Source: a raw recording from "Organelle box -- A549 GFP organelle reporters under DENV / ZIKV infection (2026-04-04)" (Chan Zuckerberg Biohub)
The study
Live A549 human lung adenocarcinoma cells, each well carrying one GFP-tagged organelle marker, were imaged in 3D every 6 h on a spinning-disk confocal under three conditions: uninfected, Dengue virus or Zika virus. The archive gives no virus dose and says only that filming began a few hours after virus was added to the infected wells.

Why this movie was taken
It is one uninfected control field (well C1) of the NCLN line, for comparison with Dengue (C2) and Zika (C3) fields filmed with the same marker, layout and fixed contrast. It was not chosen for any event and may be uneventful. Left: GFP-tagged NCLN, an endoplasmic reticulum marker, as a maximum projection that may not span the full cell depth (gamma 0.7; brightest parts can saturate). Right: label-free phase of the same field, one plane. There is no nuclear, membrane or infection channel; the archive's machine-predicted channels are not shown. Five frames at 0, 6, 12, 18 and 24 h after the first frame; 0.352 µm per pixel. Cells can move, divide or detach unseen between frames. Bleaching, drift and focus are uncorrected. Fields of one well may overlap and are not independent replicates.

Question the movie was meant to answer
Without virus, how do the ER reporter's distribution and brightness, and the cells' shape, number and arrangement, compare from frame to frame over 24 h?

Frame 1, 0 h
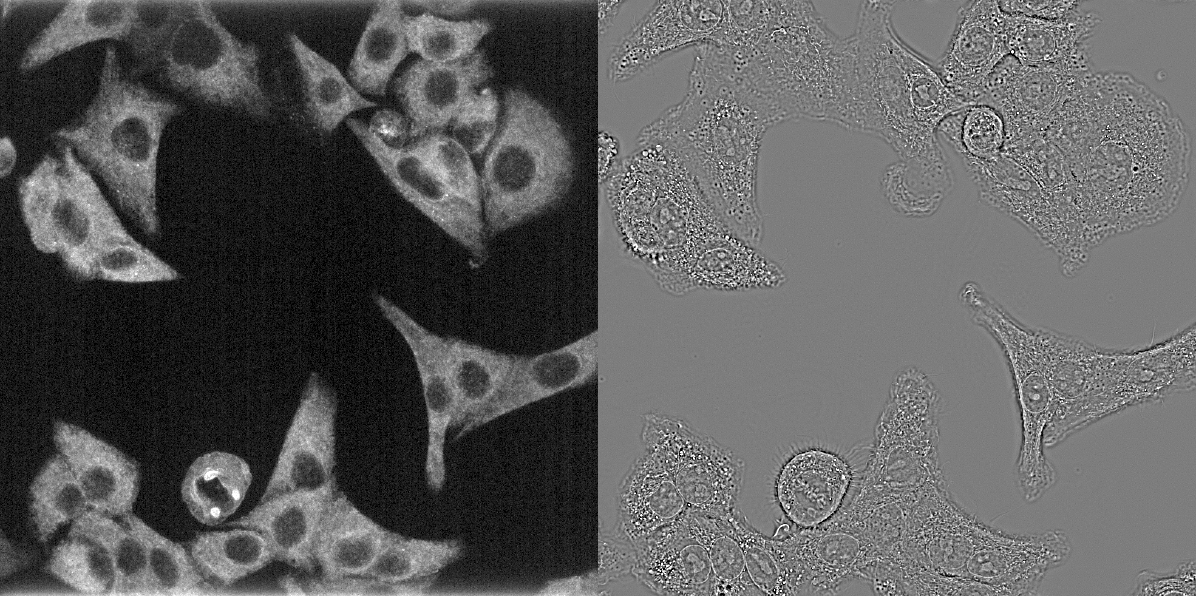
These A549 cells carry GFP on nicalin (NCLN), a membrane protein of the endoplasmic reticulum. In other work, nicalin forms a complex with TMEM147 and NOMO that joins the Sec61 translocon and helps multi-spanning membrane proteins insert and fold. Dengue and Zika remodel ER membranes to replicate, so this uninfected field shows how much the ER and the cells change over 24 h from growth, migration and division alone.

At the start the cells form spread, subconfluent islands around open substrate they could still move or divide into. NCLN fills the cytoplasm as a fine haze, leaves the nuclei dark and outlines some of them, as expected because the nuclear envelope is continuous with the ER. The signal fades toward thin edges, and a curled lamella clear in phase beneath the upper group carries almost none, so ER there is probably sparse or too thin to register. Reporter level differs between neighbours.

One rounded cell in the lower group, tethered by fine retraction fibres, has intense NCLN patches around a dark centre and a band-like texture in phase. It is probably in mitosis, with ER displaced from the chromosomes and spindle, though no DNA marker confirms this. A smaller round cell among the upper group could be dividing or dying.

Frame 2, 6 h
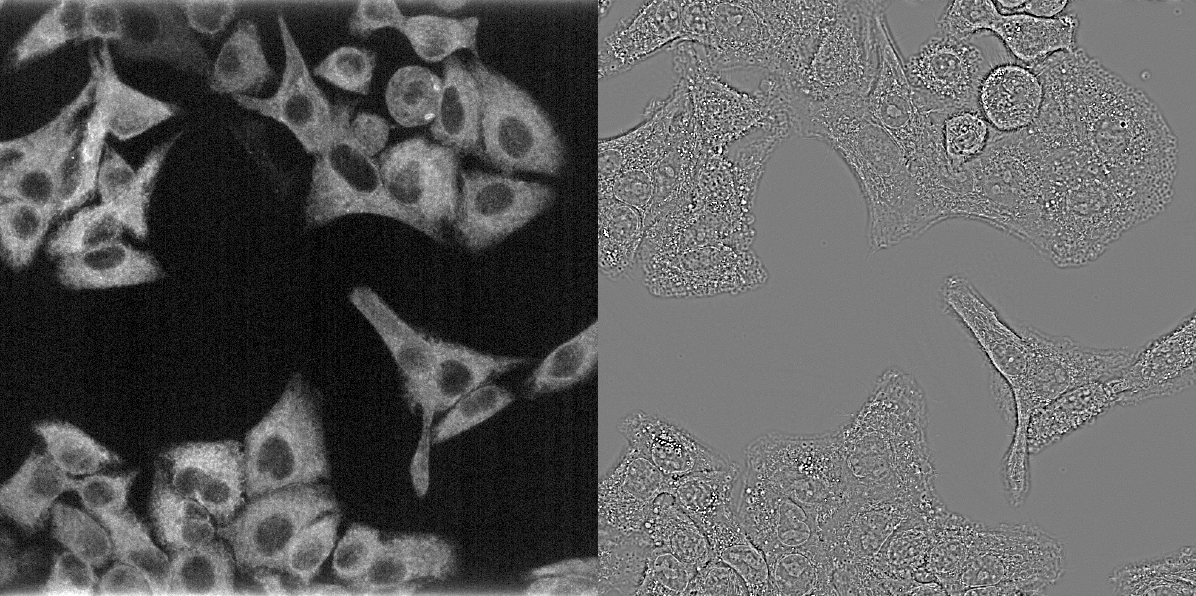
The cells kept cycling and migrating while the reporter's ER pattern stayed broadly stable. The rounded cell of the lower group is gone; at its site are a spread cell with two touching nuclear voids and a smaller neighbour, and the intense NCLN patches have given way to even haze. It probably left mitosis and re-spread, with ER redistributing around reformed nuclei, but six hours hide the division. The paired voids could be two nuclei in one cell, one lobed nucleus or overlapping daughters.

A large, newly rounded cell in the upper group has probably entered mitosis. The small round cell nearby, if the same one as before, has stayed round too long for typical mitosis, so stress or death is more likely.

The upper group has pushed its lower edge into open substrate, probably by lamellipodial crawling. Part of this front still carries almost no NCLN although phase shows a broad, granular cell area, so low reporter expression now seems as plausible as sparse ER.

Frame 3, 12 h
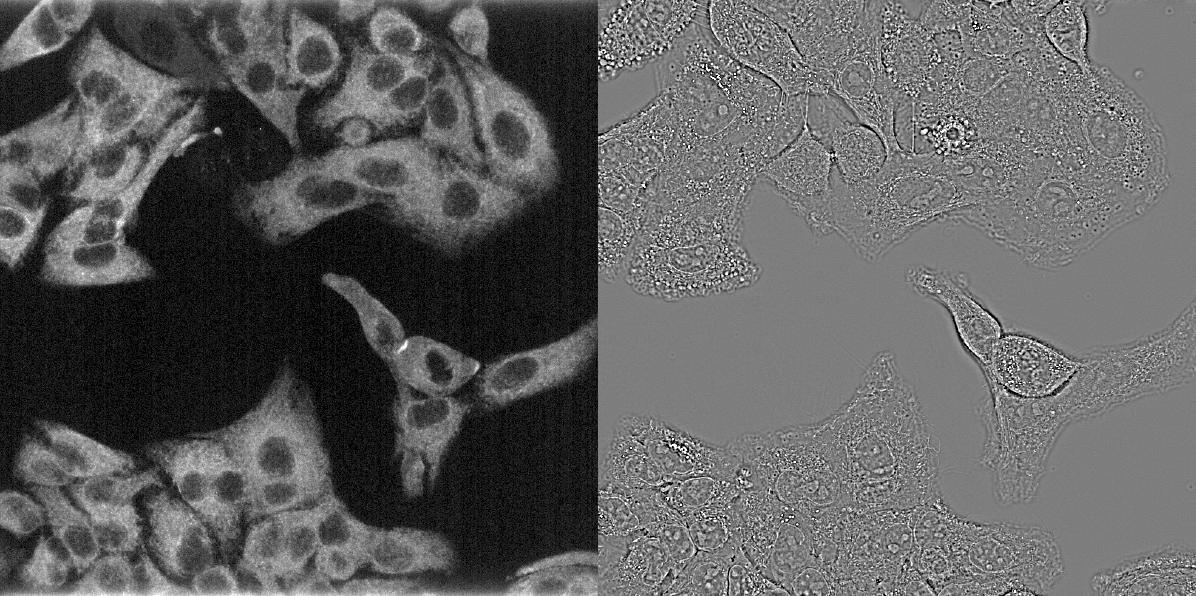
The cells kept cycling and rearranging while interphase ER held its even, nucleus-sparing haze. The large rounded cell of the upper group is gone; spread cytoplasm with two neighbouring nuclear voids lies near its site, so it probably left mitosis and re-spread. No NCLN-poor border separates the two voids, so they could be close daughters or two nuclei in one cell.

The large pointed cell of the lower group, which had one notched void at 6 h, now shows a second, smaller void beside the first inside one cytoplasm. An unseen division without cytokinesis, nuclear splitting or fusion could produce this.

At the upper group's low-NCLN front, phase now shows two similar, compact cells side by side, possibly daughters. They remain almost without NCLN although they look thicker than the earlier flat sheet, so low reporter expression now explains the dark front better than thin or sparse ER.

The persistent small round cell is now a coarsely granular body with a small NCLN ring. It may be degenerating or engulfed, though a compact living cell is not excluded. In the isolated cluster, two cells have become compact and meet at an intense NCLN spot, probably crowded or overlapping ER. One has an irregular nuclear void, so mitosis or recent division is possible but unproven.

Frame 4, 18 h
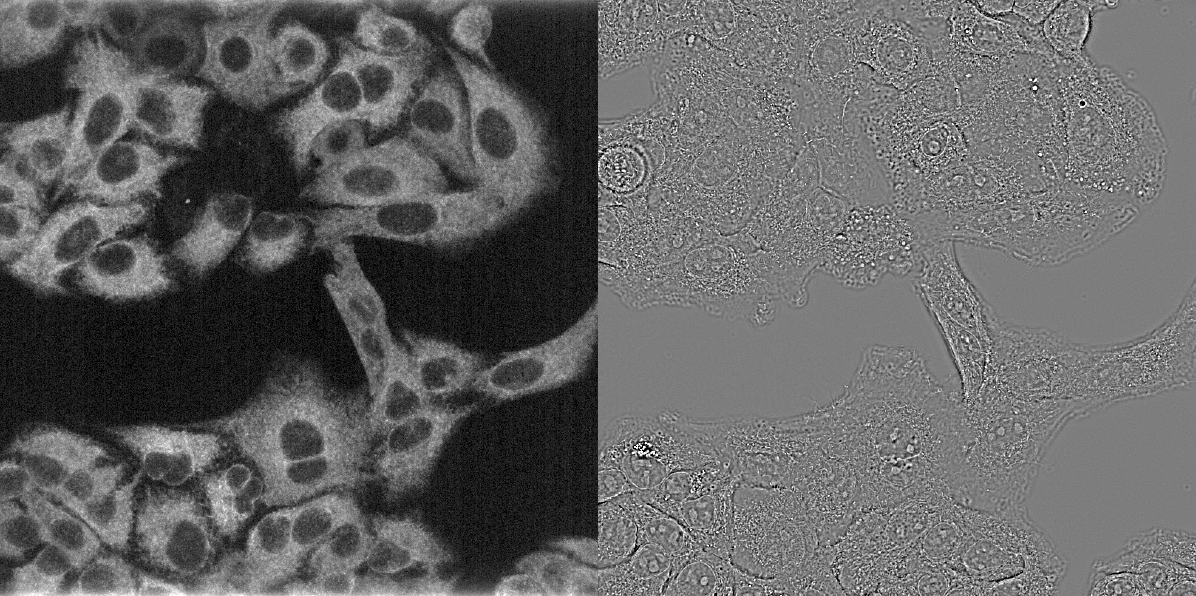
The separate islands are joining into a more continuous sheet as the cells spread and migrate. In the former isolated cluster, the compact cells have flattened and their intense NCLN spot is gone, so that ER crowding was temporary. The elongated cell now reaches the upper group, while its lower neighbours abut the lower group, so this cluster already links the two. It shows about six nuclear voids instead of four, which suggests division, though overlap or immigration could contribute.

The large lower cell has replaced its pointed protrusion with a broad lamella, where NCLN fades. Its two voids, apart at 12 h, now press together with a thin NCLN line between them, fitting two nuclear envelopes in one cell, so it is probably binucleate. The paired voids in the upper group, near the site of the rounded cell of 6 h, have closed up in the same way.

Two NCLN-positive cells now occupy the upper group's front, with nuclei rearward and ER toward open substrate. They probably moved in, because NCLN-poor cytoplasm persists behind them, though increased reporter expression is possible.

The granular body's site now holds a cell with a clear nuclear void, so that cell may have recovered or been replaced. At the left edge phase shows a rounded, refractile body with no matching round NCLN outline. It could be a mitotic or detached cell lying above the projected depth.

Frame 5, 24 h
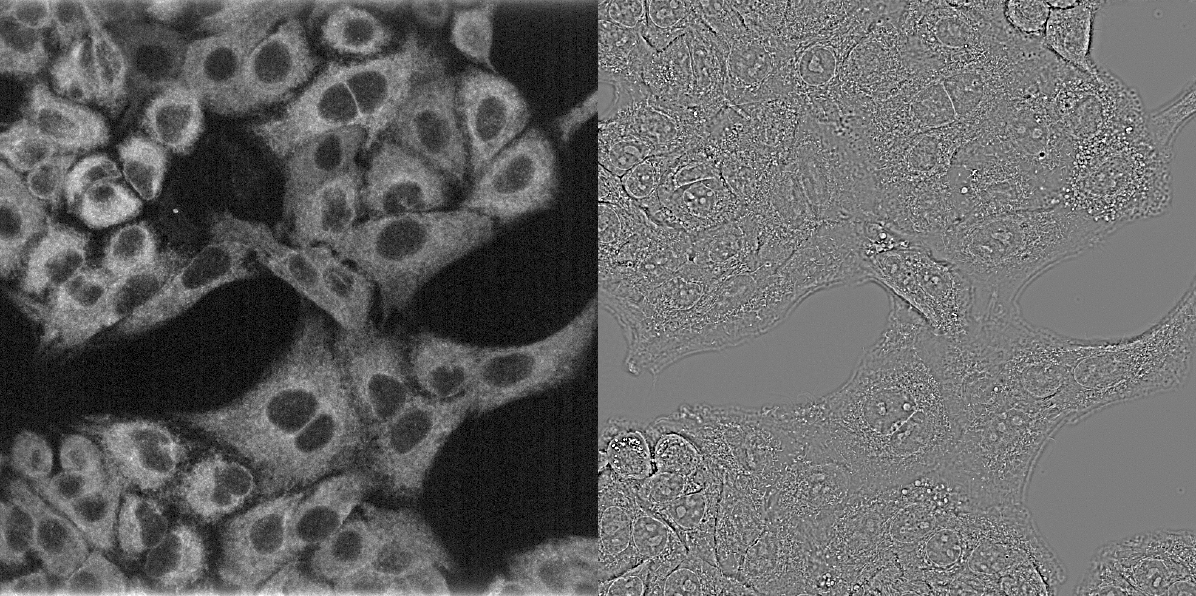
The islands have joined more fully by spreading and migration; cells cover about 80% of the field, against about 55% at 0 h. The elongated cell with two nuclear voids has shortened and shifted into the upper group's front, while the binucleate cell has extended its NCLN-poor lamella up to meet it, bridging the groups directly. The remaining gap has a smooth, concave edge, which suggests contractile tension along the front.

The binucleate cell's paired voids have turned but still share a thin NCLN line after six more hours, strengthening the two-envelope reading. In the upper group, the pair near the site of the cell that was round at 6 h shows the same single NCLN line and no NCLN-poor border, so that cell may have left mitosis without finishing cytokinesis; tightly apposed daughters remain possible. Neighbours in the lower group have lobed nuclear voids, so nuclear irregularity occurs here without virus.

Proliferation probably continued. Two intense NCLN cells now face each other across a sharp phase boundary beside the NCLN-poor patch, and two small rounded cells sit together at the edge of the lower group; both could be daughter pairs, though the divisions themselves are unseen.

The NCLN-poor patch persists, fitting low reporter expression. Typical NCLN signal in cells is about 15% below 0 h, from bleaching, focus, thickness or expression. Its interphase arrangement stays even and nucleus-sparing: over 24 h, cell shape and packing changed far more than ER pattern.

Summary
Nicalin (NCLN) sits in ER membrane, so its GFP tag shows where the ER lies as these A549 cells grow, move and divide. At 0 h, subconfluent islands carried a fine ER haze that spared the nuclei, outlined some of them and thinned in lamellae. A rounded, probably mitotic cell in the lower group held its ER in intense patches around a dark centre. By 6 h its site held spread cytoplasm with even haze, while a cell in the upper group had rounded; by 12 h paired nuclear voids lay near its place. Also by 12 h a large lower cell had gained a second nuclear void. Two compact cells in the isolated cluster met at an intense NCLN spot at 12 h and had flattened without it by 18 h. By 18 h that cluster linked the upper and lower groups, and at 24 h the binucleate-looking lower cell's lamella joined them directly. Crowding and possible daughter pairs suggest steady proliferation, although no division was caught. Interphase ER kept essentially the same arrangement throughout.

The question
The movie answers partly. ER distribution is the clearest answer: all five frames show even, nucleus-sparing haze in spread cells, with strong local concentrations mainly in rounded or compact cells (0, 6 and 12 h) and a facing pair at 24 h. Cell shape and arrangement changed much more: cells covered about 55% of the field at 0 h and about 80% at 24 h. Nuclear voids rose from about 28 to about 55 by eye, but immigration, overlap and multinucleate cells prevent equating this with divisions. Typical cell brightness fell gradually, by about 15% over 24 h, and three other uninfected fields of the well also dimmed. Bleaching, focus, cell thickness and reporter level cannot be separated, so this is not evidence of ER loss. Fields of one well give no estimate of well-to-well variation and no viral effect.

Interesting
1. Two cells may be binucleate. One in the lower group had a single notched nuclear void at 6 h, two at 12 h, and two pressed against a thin NCLN line at 18 and 24 h. A pair in the upper group, near where a cell was round at 6 h, shows the same line at 18 and 24 h. Failed cytokinesis or, for the first, fusion or nuclear splitting could explain this. I am fairly confident of two nuclei in the lower cell, less so in the upper, where apposed daughters are possible. DNA and membrane labels with imaging every 10 minutes would tell.

2. An NCLN-poor patch between the upper cells persists from 0 to 24 h although phase shows cells there, with roughly a tenth or less of typical signal where measured from 6 h, and a dim cell lies near it. Silenced or untagged cells, perhaps a clone, are likely; an altered ER is less so. Staining a second ER protein alongside GFP, then sorting and sequencing the tagged locus, would separate these.

3. Rounded cells differ: the one at 0 h has three main intense NCLN patches around its dark centre, whereas the one at 6 h is mostly hazy with small bright spots. ER can gather at spindle poles in metaphase (PMC13337110), so three patches might mark a multipolar spindle, which would fit the paired and lobed nuclear voids at that site by 6 h; mitotic stage or stress could also explain the difference. My confidence is low. DNA and tubulin labels with a death marker and fast 3D imaging would test it.

